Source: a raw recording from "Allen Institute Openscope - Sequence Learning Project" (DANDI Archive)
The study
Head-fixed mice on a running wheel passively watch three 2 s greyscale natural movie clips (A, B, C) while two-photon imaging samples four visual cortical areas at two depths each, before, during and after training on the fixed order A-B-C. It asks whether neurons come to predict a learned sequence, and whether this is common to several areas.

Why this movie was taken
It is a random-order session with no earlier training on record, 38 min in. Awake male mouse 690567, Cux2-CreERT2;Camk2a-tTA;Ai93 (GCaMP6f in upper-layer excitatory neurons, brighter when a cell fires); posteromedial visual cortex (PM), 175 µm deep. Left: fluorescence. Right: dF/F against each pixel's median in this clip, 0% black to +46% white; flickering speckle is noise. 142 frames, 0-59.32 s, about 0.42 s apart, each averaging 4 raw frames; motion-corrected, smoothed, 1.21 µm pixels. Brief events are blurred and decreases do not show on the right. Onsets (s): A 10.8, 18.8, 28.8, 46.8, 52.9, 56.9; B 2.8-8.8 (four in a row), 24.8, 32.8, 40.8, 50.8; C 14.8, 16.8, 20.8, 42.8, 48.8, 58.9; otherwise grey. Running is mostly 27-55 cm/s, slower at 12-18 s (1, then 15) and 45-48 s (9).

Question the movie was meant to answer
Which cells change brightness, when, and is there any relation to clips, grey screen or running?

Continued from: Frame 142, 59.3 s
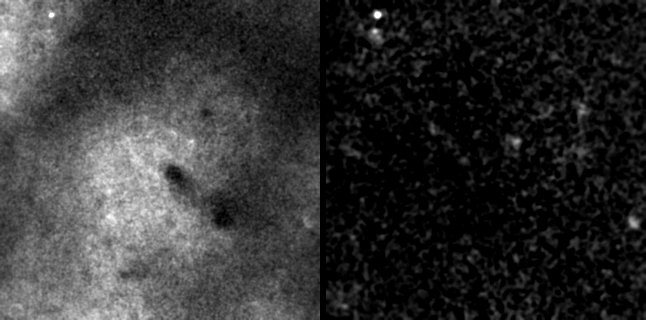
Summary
Upper-layer excitatory neurons in PM fire sparsely. Spiking admits calcium, which brightens GCaMP6f, and the signal fades as calcium clears. On grey before the first clip only faint sites were raised. In the first four B clips a few neurons brightened one after another, mostly late in the clip. From 12.6 s firing was stronger, and small groups recurred with each clip. A far-edge neuron fired in the first five C clips and was rising in the sixth (59.3 s). Late B drew the same shadow-edge and in-shadow somata, weakly, in nearly every presentation, with others joining in some (6.7, 8.8, 26.9, 34.1-34.9, 52.2 s). Clip A drew a separate far-edge neuron (29.4, 47.5, 53.9 s) and a patch-margin soma late in the clip. One soma in the bright neuropil fired mainly on grey (13.0-14.7, 45.0-46.7, 55.5 s). A field-wide rise early in B and fall late in B was nearly equal in the sensor-poor shadow and bright neuropil, and a similar clip-locked pattern appears in a V1 recording of this mouse, so it is probably screen light. The tissue pattern stayed steady, with no depth shift seen.

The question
The movie answers the question in part. Cells can be followed by position to within a few micrometres. The far-edge C neuron is the clearest (15.6, 18.1, 21.5, 43.8, 49.6 s); it prefers C but also rises weakly 0.4-0.9 s into most Bs, most at 25.2 and 33.7 s. The shadow-edge soma rises late in B only, by 7-29%. The patch-margin soma rises late in most As, and a beyond-vessel soma about 1 s into five of six. These relations exceed shuffled clip labels, but the cells were picked from the same minute, so they need fresh data. A bright patch neuron at 26.5 and 34.5 s also fired on grey, so it is not a B cell. Running shows no clear relation: active cells per frame did not follow speed, but slow periods were few. With no trained comparison, sequence prediction cannot be judged.

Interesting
1. The far-edge neuron's C preference, with weak early-B firing, could reflect tuning to a visual feature strong in C and briefly present in B. I am confident of the recurrence, less of its cause. Many repeats with a fixed cell mask, plus shuffled or edited clips, would test it, and following the cell through training would show whether its timing shifts.

2. Late B is marked by a small group with regular weak members and irregular stronger ones, so response size varies more than identity. Falling screen light makes cells easier to see then, but measured against their own surroundings these somata still rise in B and not in A or C. I am fairly confident of this. Shielding the screen light and more trials would help.

3. One soma fired in several grey periods and in no clip beyond a fading trace, during near-stillness and fast running alike. It could answer clip offset, prefer a blank screen, or be held down by clips. I am fairly confident of the association, not of the cause; it stayed silent in some grey periods. Longer grey periods, varied clip endings and pupil recording could separate these.

